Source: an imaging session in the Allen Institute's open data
# Fast motion turns down most inhibitory cells in upper visual cortex

One might expect inhibitory neurons to work hardest when the eyes deliver the most. In the primary visual cortex of this mouse, most did the opposite. Their sustained activity was highest in front of a plain grey screen or very faint stripes. It fell as moving stripes gained contrast, and fell further as the stripes sped up, until two cells in three were held below their level on grey.

A mostly deep minority, one cell in eight, was driven by those same fast stripes. Nineteen of these cells did something odd. They typically answered slow motion in about a quarter of a second, but under fast motion they climbed for a full two seconds, and they did so mainly when the mouse was running. The stripes thus changed which inhibitory cells were active, while running in front of them raised nearly all the cells together.

## The circuit and the experiment

Cortical inhibitory neurons belong to a few families, known from other work. Parvalbumin (PV) cells inhibit the cell bodies of excitatory neurons, and somatostatin (SST) cells inhibit their dendrites. VIP cells mainly inhibit SST cells, which inhibit them in return. Lamp5 and Sncg cells are concentrated near the surface. In this five-month-old female mouse, all the families carried the same calcium indicator, jGCaMP8s. Any family name given to a recorded cell below is therefore a guess.

The recording follows 492 inhibitory cells for an hour, at eight depths from 40 to 320 µm in a column 400 µm wide. That spans roughly layer 1 to the bottom of layer 2/3. Activity is given as the fractional change in fluorescence, ΔF/F. Zero is a cell's own baseline brightness and need not mean silence.

The mouse had no task and was free to run on a disc. It saw 1,094 drifting gratings in eight directions, each lasting two seconds and followed by one second of grey. In two blocks, contrast varied from 5% to 80% at a drift rate of one cycle per second (1 Hz). In two others, contrast stayed at 80% and the rate varied from 1 to 15 Hz, or 25 to 375 degrees per second. "Fast" below means 8 or 15 Hz. Stripe width never changed, so speed cannot be told apart from the rate of flicker at each point. There were also 26 blank trials, and six minutes of grey in mid-session.

Two things had to be reconstructed. The logged stimulus times ran 20 seconds early, the length of an opening grey period, and the cells' selective responses appear sharply once this is allowed for. The contrast, rate and direction of each numbered grating are inferred from the protocol and the orderly pattern of responses. Absolute directions are the least certain.

## Most cells prefer little or nothing on the screen

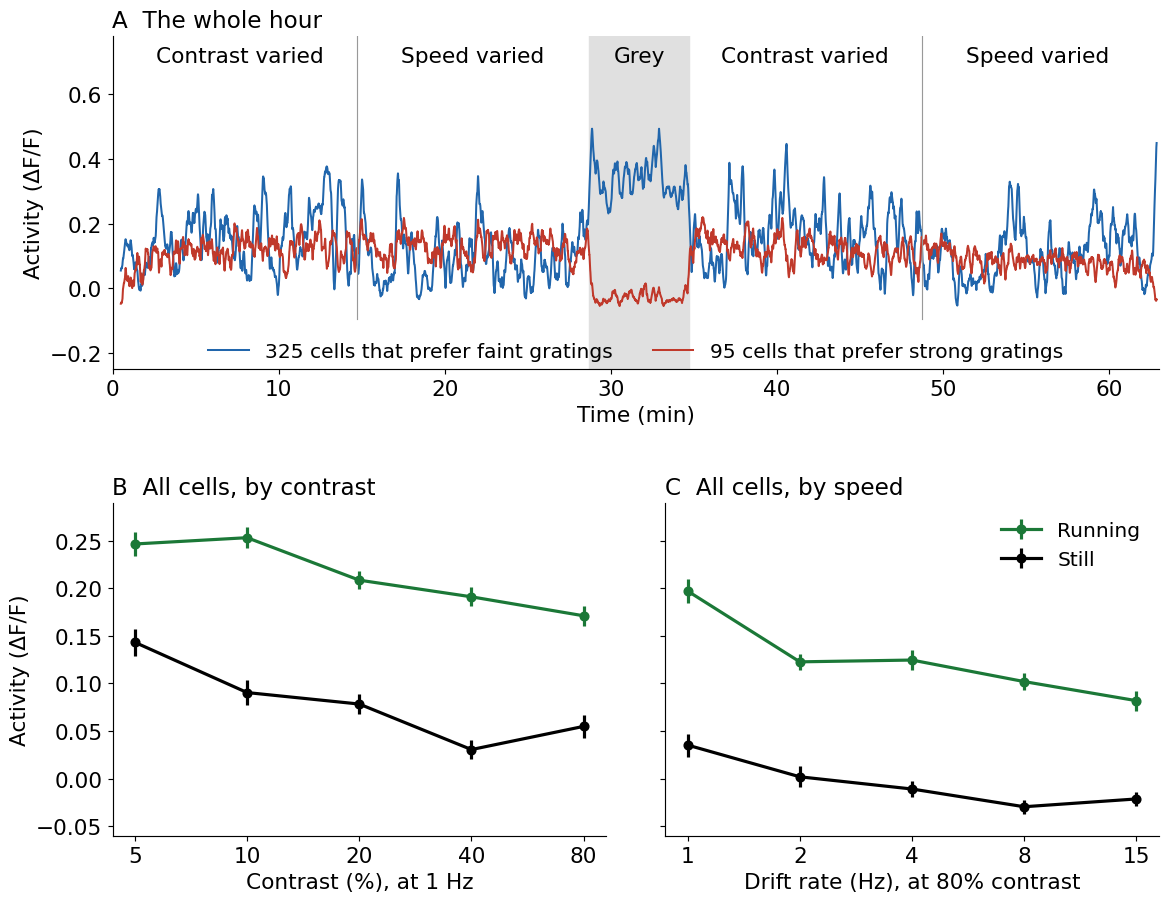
Contrast split the population unevenly. In the second half of a grating, 325 cells (66%) were more active at 5% contrast than at 80%, and 95 (19%) showed the reverse. Mean activity fell from 0.21 to 0.14 over that range. It fell whether the mouse ran or stood still (panel B). This preference took time to develop. In the first 0.6 seconds, half the cells favoured 80% contrast and only one in twenty favoured 5%.

The long grey period pulled the two groups apart (panel A). The cells that preferred faint gratings rose to an average of 0.34, above their 0.26 during the faintest grating. The cells that preferred strong gratings dropped to −0.03, from 0.25 at 80% contrast. The population as a whole averaged 0.25 on grey, when the mouse also ran more, and 0.21 in the stretches of grey when it was still. Grey beat every contrast and speed in about four cells in ten, and another quarter did best at 5–10% contrast.

Part of the apparent response to faint gratings was recovery from the grating before, since activity also rose on blank trials. Faint stripes nevertheless gave some drive of their own. With running taken into account, about a quarter of cells were more active at 5% contrast than on a blank, and mean activity dipped by about 0.04 when the faint grating ended.

A division of this kind is known. VIP cells favour low contrast and are suppressed by high contrast, whereas SST cells favour high contrast (Millman and colleagues, eLife, 2020). The surprise is the size of the majority. VIP cells make up only about a fifth of the inhibitory cells in layer 2/3, so other families probably share their preference here.

## Speed removes the opening burst and deepens the suppression

At fixed high contrast, mean activity fell from 0.14 at 1 Hz to 0.09 at 2 Hz and 0.04 at 15 Hz (panel C above). Fast gratings held 322 cells (65%) below their level on blank trials and drove only 62 (13%). Each cell's preference for fast or slow motion held from the first half of the session to the second, with a correlation of 0.91.

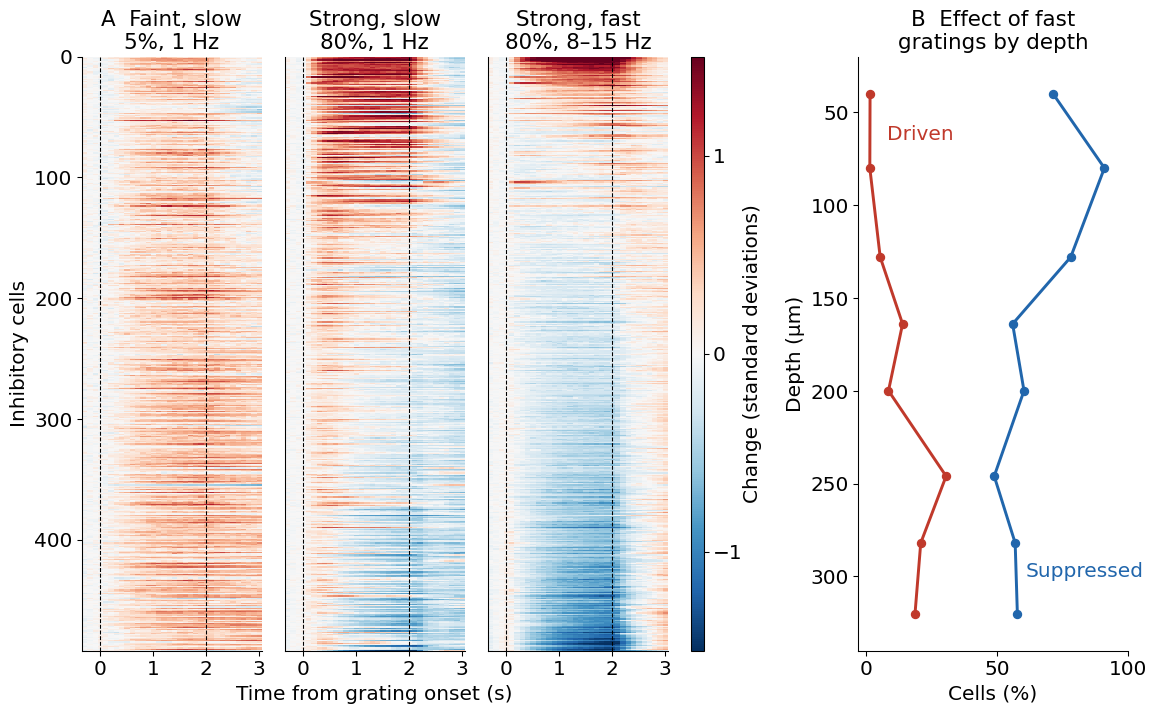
Slow and fast gratings also differed from their first moments. Panel A shows every cell as one row, with red for a rise and blue for a fall from the moment before the grating. A strong 1 Hz grating excited 267 cells in its first 0.6 seconds. Even the cells that fast motion suppresses rose at first, peaked at 0.3 to 0.4 seconds and sank below their starting level only after a second.

Fast gratings gave an early rise in just 46 cells. The suppressed cells began to fall within 0.2 seconds and were halfway down by 0.5 seconds. They regained their starting level about 0.7 seconds after the grating ended. When a blank trial extended the grey, they kept rising for nearly four seconds.

Running does not explain the fall. Fast gratings gave less activity than 1 Hz gratings in 80% of cells when the mouse was still, and in 84% when it ran. Glow from surrounding axons and dendrites may inflate the count, because that glow dimmed too. Even with all of it subtracted, 241 cells remained suppressed.

The likeliest mechanism is a loss of excitation. In anaesthetised mice, visual cortex prefers slower drift than its thalamic input does (Camillo and colleagues, Frontiers in Neuroscience, 2020). Cortex also behaves as an inhibition-stabilised network, in which inhibitory cells depend heavily on local excitatory neighbours (Sanzeni and colleagues, eLife, 2020). A fast grating might recruit a few inhibitory cells while giving excitatory cells little drive. The excitatory cells would fall quiet and take most inhibitory cells down with them. This is a guess, since no excitatory cells were recorded.

The result should not be assumed for gratings in general. With half-second, 2 Hz patches of finer stripes, Bugeon and colleagues (Nature, 2022) found most inhibitory families predominantly excited, and only Sncg cells uniformly suppressed. Such brief, slow stimuli may mainly catch the opening burst seen here.

## The cells that resist lie deep

Fast gratings drove only 2 of 130 cells at 40–80 µm. They drove 15 of 163 at 128–200 µm and 45 of 199 at 246–320 µm (panel B above). The suppressed share ran the other way, from 82% through 65% to 55%. The same gradient appeared among the brightest cells alone. Many cells brightened or dimmed over the hour, probably as the focus drifted, but among the steady ones the driven cells also lay deep.

Superficial cells were not simply unresponsive to strong stimuli. Ten of the 63 cells at 40 µm preferred high contrast, but all ten lost activity when the grating sped up. Suppressible cells near the surface also gave way sooner. A slow grating of 40% contrast already produced 73% of their full fall, against 46% in their deep counterparts.

Fast motion therefore shifts inhibitory activity away from layer 1 and towards a small group of deep cell bodies. The gradient fits the known anatomy, with Lamp5 and VIP cells common near the surface and SST and PV cells commoner below. Deep SST cells, whose axons often ascend, could be suppressing the cells above them.

The cells' fluctuations neither support nor rule out that simple seesaw. Across repeats of the same fast grating, the driven and suppressed groups rose and fell together, with a correlation of 0.57, or 0.38 after allowing for running. With all surrounding glow subtracted as well, it was about 0.1 or less. Running and shared glow may thus account for most of the agreement, and could hide any inhibition of one group by the other.

## Nineteen cells climb slowly under fast motion

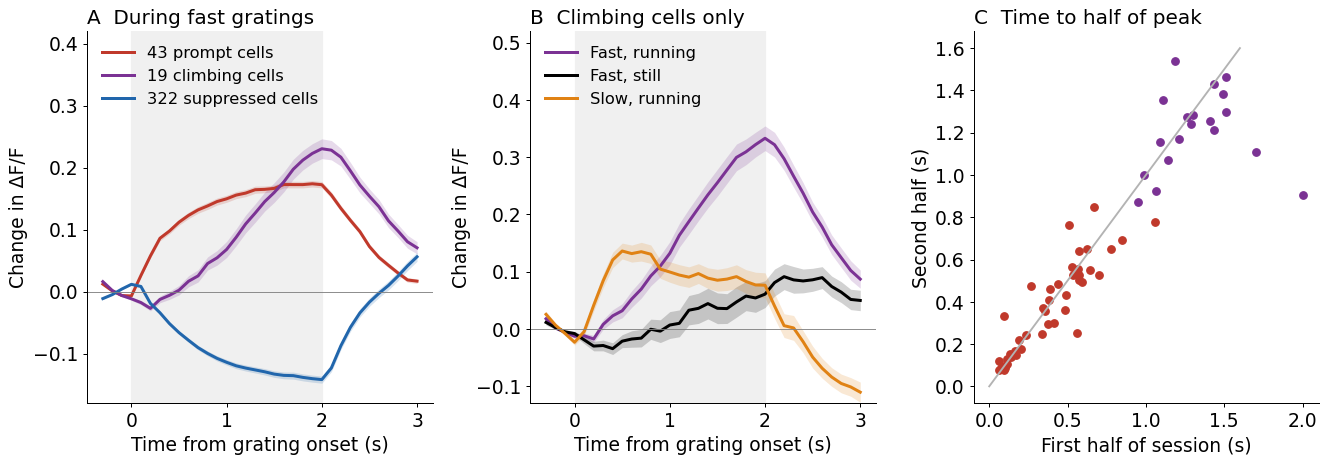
The 62 driven cells differed widely in timing. Forty-three responded promptly, reaching half their peak in a median of 0.40 seconds. The other 19 took a median of 1.27 seconds, and their average was still rising when the grating ended (panel A). The boundary at 0.8 seconds is a convenience, and the two groups may be ends of a continuum. Each cell's timing was nonetheless its own, with a rank correlation of 0.95 between the two halves of the session (panel C).

A sluggish indicator cannot account for the climb. Given a 1 Hz grating, these same cells reached half their peak in a median of 0.24 seconds. Nor did the signal leak in from surrounding tissue, which dimmed while they brightened.

The climb was much larger during running (panel B). Under fast gratings, these cells gained 0.25 on running trials and only 0.04 on still trials, and all 19 showed a difference in that direction. Prompt cells gained 0.20 and 0.11. Running also helped the climbing cells under slow gratings, where they gained 0.09 against a loss of about 0.04 when still, so its effect was not clearly specific to fast motion. They climbed on the 32 fast trials in which the mouse was already running and kept going, so they were not merely following the start of a run.

On running trials they gained 0.42 for motion along the presumed horizontal axis and 0.18 for other directions. The two horizontal directions worked about equally well. As a group, these cells thus favour fast-moving stripes of one orientation, with no preference for the front-to-back flow that running itself would produce.

Two mechanisms are plausible. Excitatory synapses onto SST cells are known to strengthen during a train of spikes, which could turn steady input into a rising response. Alternatively, these cells may be gradually released as their inhibitory neighbours fall quiet, with running supplying the drive that the release uncovers. This session cannot choose between the two.

## Running lifts almost every cell, but less uniformly on grey

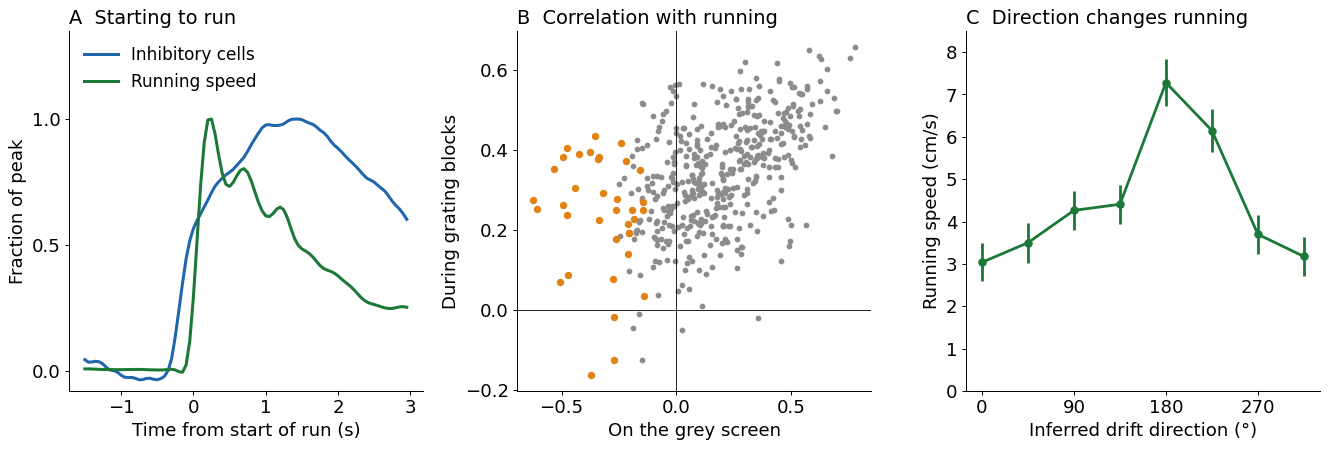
This mouse moved in fits and starts. It made 584 runs with a median length of 2.5 seconds, separated by pauses of about 1.9 seconds. Across 269 clean starts during the grating blocks, 461 cells (94%) became more active and only 5 became less so. The population began to rise about 0.2 seconds before the disc turned forward (panel A). That suggests a signal tied to preparing movement or to arousal, although an early shift of posture could contribute.

Running added between 0.10 and 0.16 to mean activity at every contrast and speed. This is as large as the whole effect of going from 1 to 15 Hz. On average, running and visual suppression behaved roughly like two separate inputs that sum.

On the grey screen, this agreement among cells loosened (panel B). The start of a run raised mean activity by only about 0.01 there, against 0.09 during the grating blocks. The median cell's correlation with running was 0.34 during the grating blocks and 0.15 on grey. Ten equally long stretches of gratings gave values from 0.28 to 0.43, so the short duration of the grey period is not the cause.

Thirty-six cells, shown in orange, were reliably less active during running on grey. Thirty-three of them had a positive correlation during gratings, and the group's median went from −0.30 to +0.25. The negative relation repeated in both halves of the grey period. Movement of the brain under the microscope is an unlikely cause, as it should not reverse with the picture on the screen.

Running is known to affect SST cells differently in darkness and during visual stimulation (Pakan and colleagues, eLife, 2016). Here a comparable change occurred with the screen lit throughout. One possible reason is that the cells most active on grey inhibit certain neighbours enough to outweigh the excitation that running brings them. There was only one long grey period, however, and the mouse may have been in a different state during it.

## A suppressed population still signals direction

Most cells cared which way the stripes moved, although the axis of motion usually mattered more than the direction along it. With running taken into account, 347 (71%) distinguished among directions of a strong 1 Hz grating, including 86% of the deep cells. On held-out trials, the population identified the direction 99% of the time at 1 Hz and 78% at 15 Hz, where chance is 12.5%. It reached 74% at only 5% contrast. Inhibitory cells probably inherit these biases from the particular excitatory cells that feed them.

At 5–10% contrast, 139 of 323 tuned cells preferred the direction presumed to be front-to-back. That matches the bias Millman and colleagues found in VIP cells. The evidence here is weak, because cells that fluctuate together do not count as independent votes, and shuffled trials gave as large a front-to-back bias 6% of the time.

The mouse itself was also tuned (panel C above). Strong, slow gratings moving in the presumed back-to-front direction brought it to 7.3 cm/s, against 3.0 cm/s for the opposite direction. Speeds before the grating were alike, and the difference appeared in both halves of the session. The animal may have been following the motion, as in a stabilising reflex. Running speed alone identified direction little better than chance on single trials, so it does not explain the cells' performance. It does mean that part of an inhibitory cell's apparent tuning can arrive by way of the animal's behaviour, perhaps including eye movements, which were not measured.

## Hardly any cell stays out of it

Only 6 of the 492 cells failed to distinguish among the gratings in some way, and that number rose only to 18 with all surrounding glow subtracted. The six were dim and barely above noise. There is no evidence here of a healthy inhibitory group that ignores vision, although a wholly silent cell could have escaped detection.

Activity was dense. Only 23 cells had the strongly lopsided traces, with a skewness above 2, that mark rare large events on a quiet baseline. On a sparseness scale where 0 means equal activity for all 80 grating conditions and 1 means activity for only one, the median cell scored 0.42. Noise alone gave 0.15. In the 175 clearest cells, large events came about four times a minute, lasted 2.1 seconds at half height and measured about 0.6 ΔF/F. These are probably episodes of raised firing, far longer than the signal from a single spike.

Much of the fluctuation was shared. One common signal carried 31% of the variation left after the average effects of contrast and speed, and running predicted only 38% of that signal. The rest may reflect arousal, which was not measured. Cells that fire steadily and share so much input can signal by falling as well as by rising. In this mouse, falling was how most of them answered fast motion.

